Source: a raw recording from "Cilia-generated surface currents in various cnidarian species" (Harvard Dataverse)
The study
The authors filmed live cnidarians of many groups (corals, anemones, corallimorpharians, zoanthids, octocorals, hydrozoans and medusozoans) with fluorescent tracer beads, to look for water movement along the body surface and any role of cilia. Usually three specimens or colonies per species were filmed; no treatments or controls are recorded.

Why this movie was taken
It is one recording of that survey, specimen #3 of three Anemonia cf. manjano, a solitary polyp with tentacles around an oral disc. A concentrated suspension of 63-75 µm beads was applied; when is not recorded. Single view, magnified colour video under red fluorescence lighting. Beads are bright dots, clumps or clouds, and discs when out of focus; glow enlarges them. Cilia are not labelled and no tissue stain is recorded. Orientation and scale are unknown; the round dark border is the edge of the optics. 261 frames, 0.1668 s apart, 0 to 43.4 s, spanning essentially the whole video (one frame in 5 kept, margins cropped, gamma 0.7). Beads can also move by sinking, leftover flow or the animal's own movements, and can stick in mucus; whole-view shifts and focus or brightness changes can come from the camera or operator.

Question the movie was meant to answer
Do beads move relative to the animal's surface, and if so where, in what direction and how steadily?

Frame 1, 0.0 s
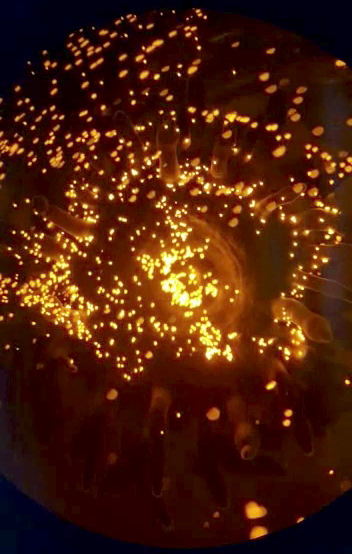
The animal is an Anemonia polyp viewed toward its oral disc, with tentacles surrounding the disc and concentric folds near its centre that are probably the lips of the mouth. In sea anemones generally, the body wall is two cell layers around mesoglea. The outer epidermis carries beating cilia, gland cells that secrete mucus, and stinging cnidocytes, while epitheliomuscular cells bend the tentacles and disc. Known ciliary currents in other anemones sweep particles across the disc, either outward for cleaning or toward the mouth in feeding, and in some species lip cilia reverse their effective beat when food is sensed. The beads test whether such transport occurs here; cilia themselves are not visible.

At this moment the polyp is open, its tentacles extended, and it already carries a heavy bead load. Beads crowd beside the mouth folds and among the tentacle bases on one side, with sparser beads across the disc between them, while the disc on the opposite side of the mouth is nearly bare. This patchiness could reflect ciliary sorting, mucus trapping, or simply where the suspension landed. Larger blurred discs beyond the tentacles lie at other depths, perhaps still suspended. One frame cannot show direction, so transport remains to be tested.

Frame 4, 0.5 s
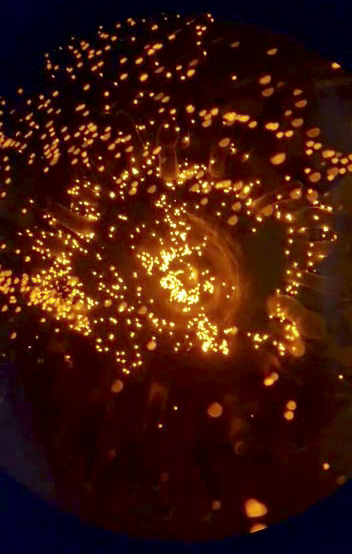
The polyp shows no clear bead transport over this half second. The beads on the disc keep their spacing from one another, from the tentacle bases and from the mouth folds, and the tentacles neither bend nor contract. The mouthside heap now resolves into separate beads around a small gap, while the tentacles on the nearly bead-free side blur; this is a focus change, so the gap is not evidence of swallowing or clearing.

A 63-75 µm bead riding a brisk ciliary current would probably have begun to leave its neighbours, but slow transport could easily escape notice over so short a time. Mucus may be binding the beads, or they may simply be resting where ciliary drive is weak; the movie cannot yet separate these.

Beads beyond the tentacles also largely keep their mutual pattern, so many have probably settled on a surface at another depth rather than being suspended as I suggested; their small offsets against the disc fit changing focus or viewpoint.

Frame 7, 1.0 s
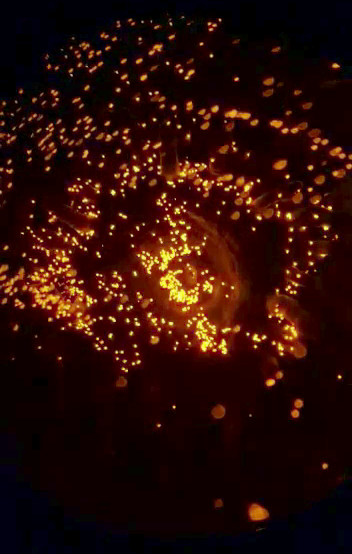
The polyp still holds its surface bead load almost stationary. Sharp beads around the mouth, across the disc and along the tentacle bases keep their arrangement through 1.0 s, with no stream heading inward to the mouth or outward to the tentacles. Any ciliary transport is therefore too slow to show here, or mucus adhesion and bead weight are outweighing it; the frames cannot say which.

The tentacles probably remain extended: their tips fade as the whole view darkens, but the beads around their bases do not draw inward as they would in a contraction.

Some larger, blurred beads over the disc margin and beyond the tentacles shift slightly against the sharp beads. Other beads outside the crown stay exactly where they were, so a change of viewpoint is unlikely, and some of the moving ones are probably suspended above the animal and drifting in water. My earlier inference that many had settled therefore fits only part of them. Nothing yet ties the drift to cilia.

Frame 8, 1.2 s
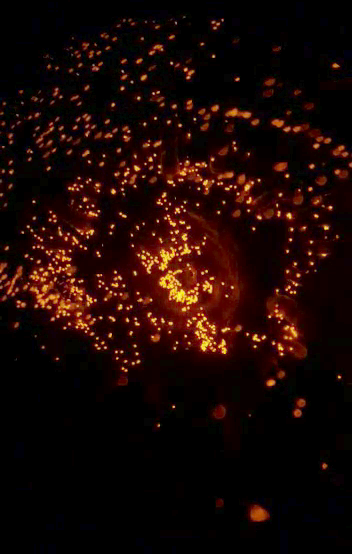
The polyp still shows no resolvable surface transport over this fifth of a second. Beads around the mouth lips, across the disc and among the tentacle bases keep nearly the same neighbours and spacing. The faint tentacle outlines neither bend nor shorten, so the ectodermal muscle is producing no visible movement. The near-stationary load remains consistent with mucus holding the beads or with weak ciliary drive, and the interval is too brief to rule out a slow creep.

Among the outer beads, many appear stretched in roughly parallel directions, but they were already stretched at 1.0 s and barely advance, so this is probably an optical effect and not a flow streak. Blurred beads beyond the opposite tentacles edge slightly in the same sense as before. That could be residual drift above the animal or a small viewpoint shift. The overall dimming says nothing about bead loss.

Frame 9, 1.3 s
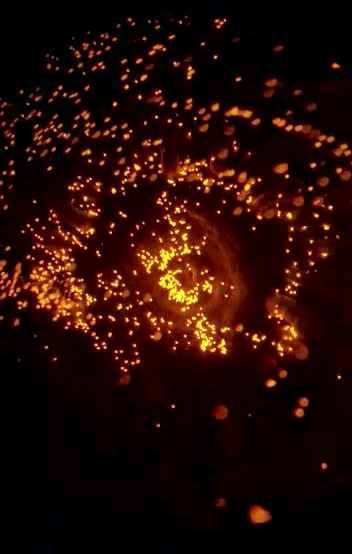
The polyp remains at rest, holding its bead load without visible transport. The beads curving around the small gap near the mouth, the scattered ones on the disc and the short rows beside the tentacle bases all keep the same neighbours. The gap neither widens nor closes, and no bead enters it, so there is no sign of swallowing or of lip movement. Its central position within the concentric folds makes it a plausible mouth opening, though the frames do not show a passage into the pharynx.

As the view brightens again, the folds and tentacle outlines return in the same places with the same beads. This supports the earlier reading that the dimming was optical and that the tentacles had stayed extended. Adhesive mucus or weak ciliary drive could still explain the stillness. The blurred beads at other depths shift only slightly, too little to separate residual drift from a viewpoint change.

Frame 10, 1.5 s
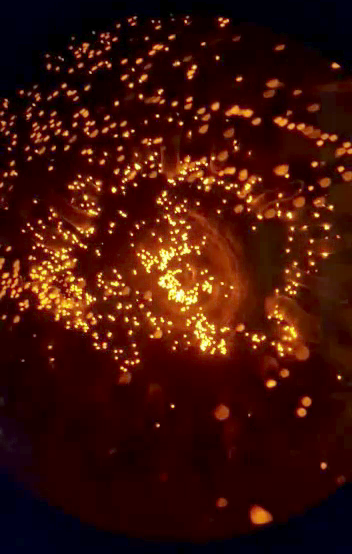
The polyp keeps its tentacles extended and its bead load in place, with no resolvable transport in this sixth of a second. As the view brightens, more of the tentacle outlines emerges: their sides are unchanged in shape and the same beads sit at their bases, so the ectodermal muscle has not visibly shortened or bent them. Beads around the mouth and across the disc keep their neighbours, and the small central gap neither widens nor takes in a bead.

The clearer outlines show several tentacle shafts carrying few sharp beads while their bases and the spaces between them are crowded. Beads may have rolled or been swept off the shafts and lodged where mucus or tissue creases hold them, but that would have happened before this interval, and beads higher on the shafts may simply be out of focus.

The disc may not be fully at rest, however. Over the last second the tentacle bases across the mouth from the bead-poor tentacles have edged about 4% farther from it. Beads beyond the tentacles creep too while others out there stay fixed, so moving water or tissue is likelier than a viewpoint change.

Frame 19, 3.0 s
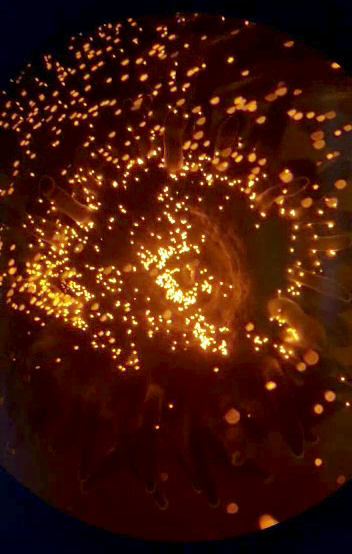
The polyp is slowly spreading its oral disc, though only part of it. The tentacle bases across the mouth from the bead-poor side move 3-4% farther from the mouth in one and a half seconds and carry their beads with them, while the mouthside cluster and the loaded lateral heap keep their spacing. Because tissue and beads move together, this is probably relaxation of disc muscle or internal pressure and not transport over the epidermis. The beads keep the same neighbours and the central gap takes in none, so no brisk ciliary stream is evident at these sites; mucus, bead weight or weak beating could each explain that.

The tentacles are extended around the bead-poor side too, where blunt-tipped shafts come into view nearly bead-free, so retraction does not explain the missing beads. They appear as visibility improves, without visibly elongating.

Beyond the crown, many beads drift outward, and several blurred discs around the bead-poor margin shift steadily by more than their blurred width, while other outer beads stay fixed. This favours suspended beads in moving water over a viewpoint change. Nothing ties this drift to cilia.

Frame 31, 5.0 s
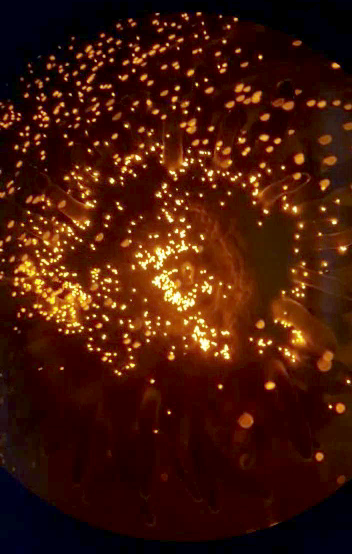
The polyp goes on spreading its disc while beads beyond its surface travel past extended tentacles. The distance from mouth to tentacle bases grows by another 2-4% in two seconds on most sides, though hardly at the loaded heap, and the settled beads ride outward with the tissue, keeping their neighbours. This is probably slow relaxation or inflation. Whatever the cilia are doing, they drive no detectable stream through the mouthside cluster; mucus, bead weight or weak beating remain possible causes.

Beyond the bases, one blurred bead advances steadily past a tentacle whose outline barely changes. Two neighbouring groups farther out move in partly opposing directions and draw together. A simple sideways viewpoint shift would not produce this, so suspended beads in sheared or eddying water are more likely. A dark rounded tip, probably a tentacle's, emerges beside them, so tentacle movement could contribute.

Some tentacle tips on the bead-poor side shift slightly outward relative to their bases, as slow bending or extension would do. The source of the water motion remains unknown.

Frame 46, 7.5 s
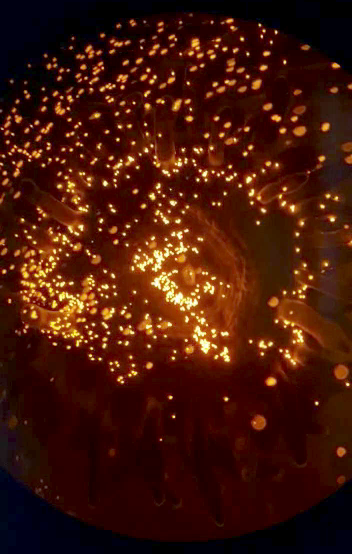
The polyp shifts part of its crown sideways while water above it carries beads across the disc. On the heavily loaded side, tentacle bases and the beads lying on them slide together toward the dark side by about a twentieth of the crown's width, while the mouth hardly moves. Tissue and settled beads move as one, so slow muscular bending of the disc is probable; it is not beads gliding over epidermis. The mouthside cluster keeps its neighbours, and adhesion or weak ciliary drive there remain possible.

Several larger, blurred beads move differently. One leaves the disc toward a tentacle base, another shifts from the bead-poor disc edge toward a nearby tentacle, and beads beyond the tentacles keep moving. These unequal displacements favour suspended beads in weak, uneven flow; its source is unknown. A blurred bead also appears beside the central gap, but the lips show no clear grasping and no bead is seen entering.

On the dark side, a small, sharper bead moves outward and closes on a neighbour. One bead cannot establish outward ciliary transport.

A tentacle becomes visible within the lateral bead heap, probably because overlying beads drift off and the sector bearing it moves. Other tentacles do not retract.

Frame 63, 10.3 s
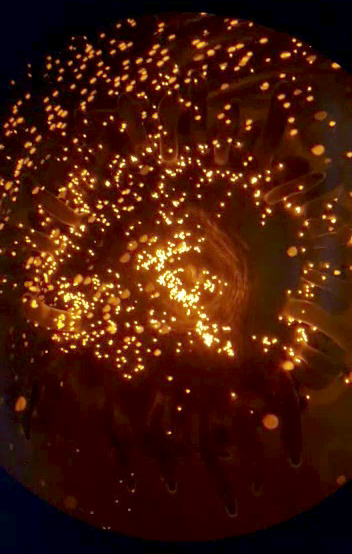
The polyp now has two streams of beads moving in opposite directions over its disc. Close to the tissue, sharp beads come in between the tentacles on the heavily loaded side and round the crown opposite the dark side, and all run the same way, across the disc toward the dark and bare sides. On the loaded side they first pack beside one tentacle, then fan out beyond its base, while the lateral heap thins at its outer edge. My earlier statement that the beads at the bases stay locked in place no longer holds for this sector.

At the same time, larger, blurred beads travel outward over the same disc toward the tentacles. Opposed motion at different depths rules out a simple view shift and suggests a recirculating flow, with the inward flow nearer the surface. Cilia could drive the inward layer, but residual eddies or beads slipping off the tentacles could too.

The mouthside cluster keeps its arrangement and the gap takes in no bead, so no delivery into the mouth is seen. Bases on the bare side move farther from the mouth, continuing the spread. The tentacles stay extended without a clear sweeping stroke, making muscular pushing a less likely cause.

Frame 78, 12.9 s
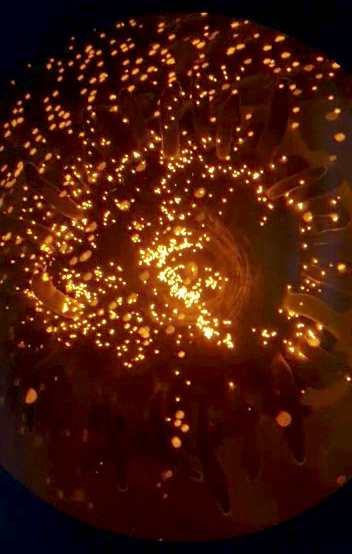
The polyp's two opposed streams persist, and beads also come in over a second, formerly bare sector. On the dark side, a few faint beads near the tentacle tips travel steadily toward the disc, converging into a short file, brightening and then blurring as they come. Their changing focus suggests that they ride up in water and are not stuck to epidermis.

Higher over the heavily loaded side, several larger blurred beads cross the disc outward to the tentacles, as the dark-side file would if it continued. Close to the disc, sharp beads run the opposite way, from the tentacles opposite the dark side toward the mouth and bare side. Opposite flow at two depths fits recirculation. Cilia could drive it, but residual or thermal eddies could too.

The loaded sector swings back to about where it lay before its earlier sideways shift, its settled beads moving with it. Within it one tentacle in the lateral heap emerges further and its outer part swings aside. Slow bending by its ectodermal muscle is probable, so local stirring may help spread the beads there, softening my earlier doubt about muscular pushing. The mouthside cluster stays put and no bead visibly enters the gap.

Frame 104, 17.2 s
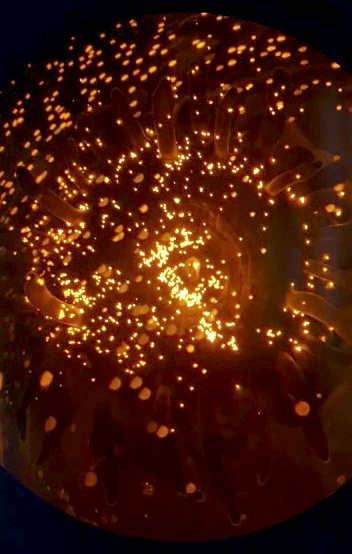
The polyp's bead file from the dark side now reaches the disc, giving the clearest view so far of recirculation. The beads pass inward between the tentacles, then spread apart, enlarge and veer over the heavily loaded disc. Since they overlie its sharp beads, their growing blur probably means that they are lifting away from the epidermis. Other blurred beads over the same disc go outward toward the tentacles.

The turn itself now shows. On the loaded disc, beads that had run toward the dark side close to the tissue slow, blur and start back the other way with the upper layer, as water would if it rose there. Elsewhere sharp beads still stream in over the bases opposite the dark side and onto the formerly bare disc beside the mouth. Steady travel at both levels fits ciliary driving, but residual or thermal circulation remains possible.

The lips are opening: the central outline lengthens by roughly a third while the main mouthside cluster holds, and no entry is visible. Tentacle tips on the dark side splay farther apart, and the tentacle in the lateral heap bends slightly more. Slow muscular movement is likely, but without a stroke that matches the continuous bead motion.

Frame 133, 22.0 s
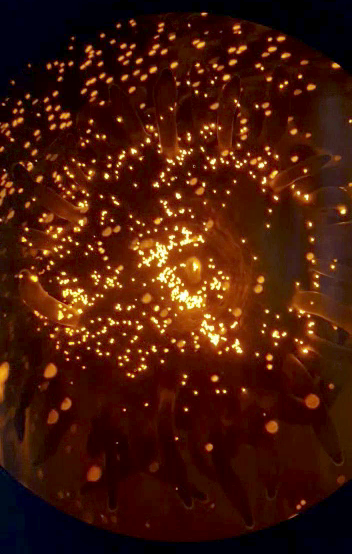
The polyp's surroundings keep recirculating. Over the heavily loaded disc edge, three blurred beads travel outward past the tentacle bases as a loose group, while the sharp settled beads beneath mostly keep their pattern. Close to the disc, other sharp beads keep running the opposite way, past the mouth toward the dark and bare sides. Beside the mouth one of these slows, blurs and starts back, another case of a bead passing from the lower stream to the upper one. On the dark side, one bead starts inward between the tentacles and then curves toward the bare side, so inflow can turn before reaching the mouth. The steadiness, without a matching tentacle stroke, fits ciliary driving, but residual or thermal flow remains possible.

The lateral heap thins further, exposing another tentacle, as blurred beads leave the gaps between tentacles. The lips continue to part slowly around a bright lining. The mouthside cluster holds, and no entry into the mouth is visible.

Tentacle bases on the bare side and opposite the dark side move a little farther from the mouth, and dark-side tips splay further. Beads outside the crown stay fixed, so the polyp is probably still spreading its disc.

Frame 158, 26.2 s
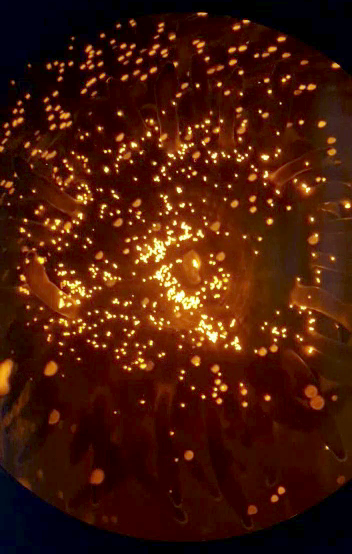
The polyp's mouth continues to open: the central outline lengthens by about a quarter and becomes uneven, mostly after 24 s, while the neighbouring bead cluster keeps its pattern. Slow relaxation of lip muscle or slight protrusion of the pharynx is probable. No bead is seen entering, so this is not evidence of feeding.

Water above the disc flows on steadily in two layers. A blurred clump leaves the edge of the mouthside cluster and crosses the heavily loaded disc to the tentacle bases, with other blurred beads on nearly parallel paths, and from the dark side a bead passes inward between the tentacles in the same direction. Nearer the disc, sharp beads go the opposite way past the mouth, and some arrive as a loose group among the dark-side tentacle bases. One that had come in over the bare disc slows beyond the mouth, blurs and turns back with the upper layer, which links the two streams. A second dark-side bead veers toward the bare-side tentacles, so flow is not uniform. Cilia could contribute, but residual or thermal currents remain plausible.

The bases opposite the dark side move outward by about 3%, with their beads, as the disc spreads further.

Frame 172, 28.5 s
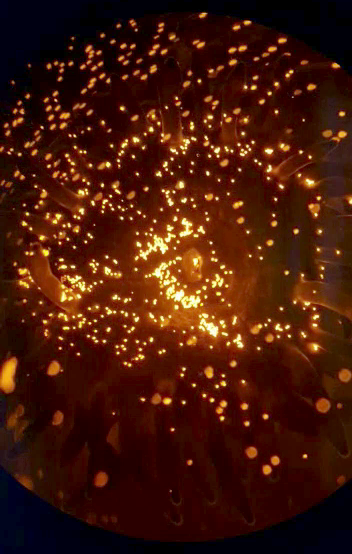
The polyp's disc spreads again beneath steady, opposed streams. The bases opposite the dark side move about 4% farther from the mouth and bare-side bases about 3%, carrying their settled beads, while beads outside the crown stay fixed; muscle relaxation or internal pressure is a probable cause.

From the dark side, three blurred beads travel inward between the tentacles, with one overtaking its two neighbours, while another reaches a tentacle base. Blurred beads beside the mouth and over the loaded disc continue outward to the tentacles there, some passing over a tentacle base. Nearly all sharp moving beads go the other way, past the mouth toward the dark side, where some slow down among the tentacle bases. The two directions at two depths favour a recirculating cell over a single through-stream.

Near the bare side, a pair separates as one bead moves sideways and the other nearly stalls. Such shear fits water slowed and split by tentacles. Cilia may contribute, but residual or thermal flow could do the same.

The mouth keeps its broadened outline, and its bright interior changes shape slightly, perhaps from small lip movements. The beads passing nearby do not visibly enter, so feeding remains unsupported.

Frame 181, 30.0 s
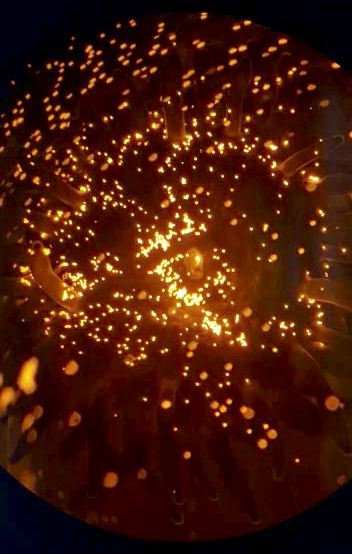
The polyp's overlying water still runs in opposite directions at two levels. One blurred bead separates from a nearly stationary neighbour at a dark-side tentacle and travels steadily onto the loaded disc, ending over the sharp beads at its edge. Another crosses the disc from beside the mouth in nearly the same direction. Of the three beads seen moving inward from the dark side, the faster one pulls farther ahead. Sharp beads near the disc move the other way, toward the dark side.

Where the dark and loaded sides meet, a large clump and several blurred beads move together along the outside of the tentacle crown, roughly crosswise to both streams. They keep much of their mutual spacing, so they may share one layer, perhaps a surface film, and say little about the circulation over the disc. Cilia, residual eddies or thermal circulation could drive the opposed streams.

The bare-side bases move a further 4-5% from the mouth in this interval and take their settled beads along, so the disc is still spreading. Dark-side tentacles show no stroke that would push the suspended beads. The mouth stays broadened, with no bead seen entering.

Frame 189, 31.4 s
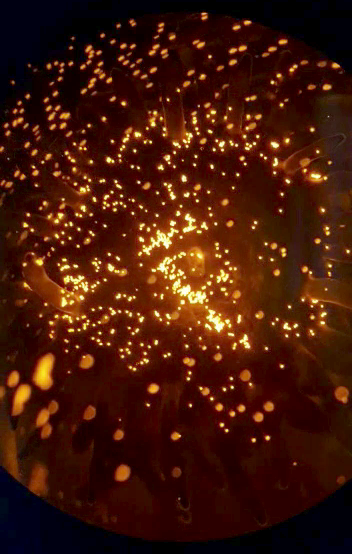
The polyp continues to sit beneath steady, layered flow. From the dark side, several moderately blurred beads keep moving inward between the tentacles, and another crosses the loaded disc above the sharp settled beads, which hold their pattern. Nearer the disc, sharp beads move in the opposite direction toward the dark side, so the layers still run against each other. Their even pace, without pulses, suggests continuous forcing: cilia are possible, but residual or thermal flow would look similar.

The large clump and the bigger blurred beads still travel sideways along the dark-side crown. One crosses paths with a smaller bead that moves inward and slightly the opposite way, so a single view shift cannot explain both; they probably ride different layers. Some dark-side tentacle tips also shift slightly in the clump's direction, so tentacle movement may add to its drift.

Opposite the dark side, a blurred bead carried outward stalls near the tentacle bases, where the upper stream ends.

In the lateral heap, the curved tentacle's tip swings slowly outward while its base stays put, probably by muscular bending. The mouth remains broadened, with no bead seen entering, and the disc barely spreads in this interval.

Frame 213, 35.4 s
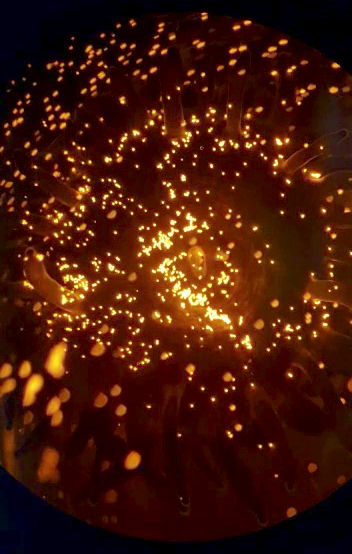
The water over the polyp keeps flowing as a coherent stream: at least five blurred beads follow one another inward between the dark-side tentacles along almost the same curved track at nearly equal speed, and upper-layer beads cover roughly 8% of the crown's width each second. The leaders cross the loaded disc edge toward the lateral tentacles, so this inflow bends across the disc and is not aimed at the mouth. Sharp beads nearer the disc run the opposite way at less than half that pace. The return turn is now seen too: a blurred bead that had stalled at the bases opposite the dark side sharpens, as if sinking toward the tissue, and starts back across the disc. The large clump and its neighbours only drift slowly sideways. The dark-side tentacles make no stroke to match. Steady ciliary pumping would fit, but so would residual or thermal flow.

The mouth narrows again to a smoother oval. The outer end of the mouthside cluster stretches into a line along a brightening fold, so that part no longer stays fixed; slow muscular reshaping around the lips is probable. Bright points within the oval may be beads or lining, but none is seen entering.

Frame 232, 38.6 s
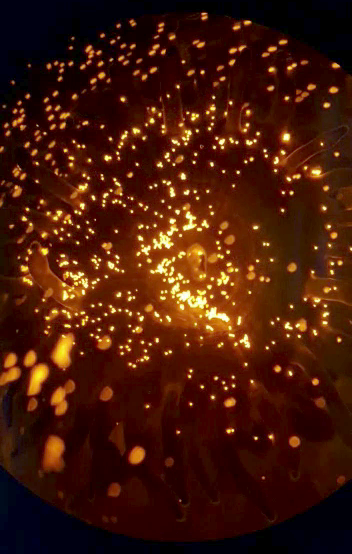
The water over the polyp still carries suspended beads inward between the dark-side tentacles, at an even pace and in several parallel lanes. Two members of the earlier file pass the large clump closely and reach the curved lateral tentacle. Nearer the bare side, two other blurred beads advance inward by nearly equal steps. Beneath them every sharp moving bead over the disc goes the opposite way, toward the dark and bare sides, including the one that turned back from the bases opposite, which is now passing the mouth. This points to continuous forcing of a recirculating cell; ciliary pumping is possible, but residual or thermal flow is not excluded. A later bead takes a more outward path behind the slow blurred group, so the inflow spreads out along the crown.

The clump and its large blurred neighbours shift slowly and almost rigidly, keeping their mutual spacing. They probably share one plane, perhaps a surface film, and say little about the flow over the disc.

In the mouth, a dark slit becomes clearer within the bright oval, probably as the lips or pharynx lining slowly reshape. The settled beads beside it largely hold, and none visibly enters.

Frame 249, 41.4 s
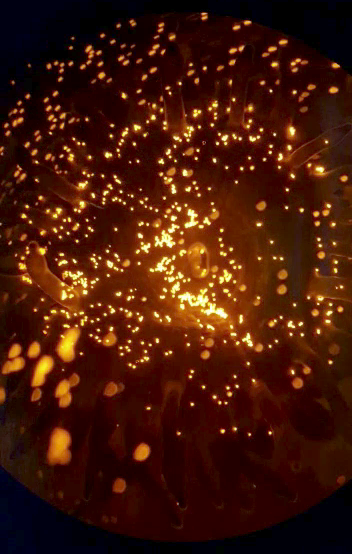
The polyp's overlying water runs as a broad, steady upper stream across the oral disc, past the mouth, with a lower stream against it. Three blurred beads beside the lips advance by nearly equal steps along almost parallel paths toward the tentacles opposite the dark side; one skirts the lip and is carried on over the settled mouthside beads without being drawn in. Other beads cross the bare disc the same way, while still more enter between the dark-side tentacles, moving slower than those near the mouth, as expected if tentacles slow the water. Sharp beads close to the disc come the other way from the bases opposite, passing the mouth on both sides. Neither layer converges on the mouth, which argues against mouth-directed transport.

The bare disc is therefore supplied with beads at two levels, yet few settle there, so its sparseness need not mean that its epidermis clears them.

The settled load holds apart from slight further spreading, and no tentacle stroke matches the motion. Cilia could drive this continuous flow, but thermal or residual currents could too. The mouth stays oval with its slit open, a posture that shows no feeding.

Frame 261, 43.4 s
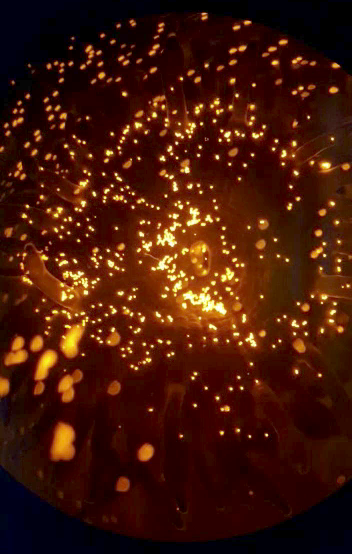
The polyp ends the movie under the same two opposed streams. Blurred beads cross the bare disc on nearly parallel paths at an almost constant pace, and those in front pass a tentacle base without lodging, while settled beads beneath largely keep their neighbours. Such even transport, with no matching tentacle stroke, fits cilia or persistent thermal or residual flow.

One thin strand slides the other way, from the lateral tentacle side toward the mouth, in step with the sharp beads near the disc. It is probably a fibre or mucus thread carried passively in the lower counter-current, though a small animal swimming with it is not excluded.

Both streams now pass directly over the open mouth. A blurred bead crosses the dark slit and continues over the bright lining toward the far lip, remaining visible, so it passes above the opening. From the opposite side a smaller bead and a close pair cross the lip onto the lining, and a fine speck lies over the slit in the last frame. The movie stops before their fate is known, and the lips stay open without grasping. The movie therefore shows steady, layered flow over the animal, but neither its cause nor swallowing.

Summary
The polyp is a muscular disc whose ciliated, mucus-secreting epidermis could hold or move particles; neither cilia nor mucus is visible. From about 0.5 s it spreads its disc slowly, carrying settled beads outward. Between 5.0 and 12.9 s the loaded sector swings toward the dark side and back, and a lateral tentacle then curves. From 7.5 s suspended beads run in two opposed layers: sharp beads near the disc move from the tentacles opposite the dark side past the mouth, and blurred beads above go back. The lips open slowly from about 13 s, and a slit shows by 38.6 s. No swallowing was seen.

By 43.4 s the crown is about a fifth wider than at 0.5 s, roughly half of it gained before 12.9 s. The bare side and the side opposite the dark tentacles gain most, the loaded side little.

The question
Largely answered for suspended beads. They move relative to the animal, steadily and without pulses. After 7.5 s nearly all sharp moving beads over the disc go one way, and most blurred ones the other, at up to twice the pace or more. Beads slow, blur and turn back on the loaded disc and beyond the mouth (15-27 s), and one sharpens and turns at the opposite end (30-35 s). This is recirculation, not centred on the mouth.

Settled beads move mainly with the tissue; no surface transport of them is established. Cilia remain possible, but residual or thermal flow is not excluded. Another file of this dataset, labelled specimen 1, shows this same animal and the same beads running 3.5 times slower with distinct intermediate frames. Speeds per second are therefore uncertain, probably too high here, and the two files are not independent specimens.

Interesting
First, the circulation spans much of the crown, about 5 mm or more if a focused bead image approximates its true size. Ciliary vortices on a stony coral measured 0.2-0.5 mm under imposed flow (PMC7200650), and in black corals ciliary flow rises to the mouth and runs out to the tentacles (PMC13319206), unlike the one-way lower stream here. A dish-wide convection cell deserves testing. Confidence is high in the two layers, low in the cause. Compare live, cilia-arrested and model polyps under the same lighting.

Second, the disc widens as the mouth opens. I am fairly confident of this, since outer beads stay fixed, but not of its trigger. Track tissue landmarks with and without beads, and under muscle relaxant.

Third, beads cross the open mouth from both directions at the end, and some lie over its lining. The polyp may be ignoring inert particles, or some may enter later. Confidence is low. Compare plain and food-coated beads, using side views and checking the gut afterward.

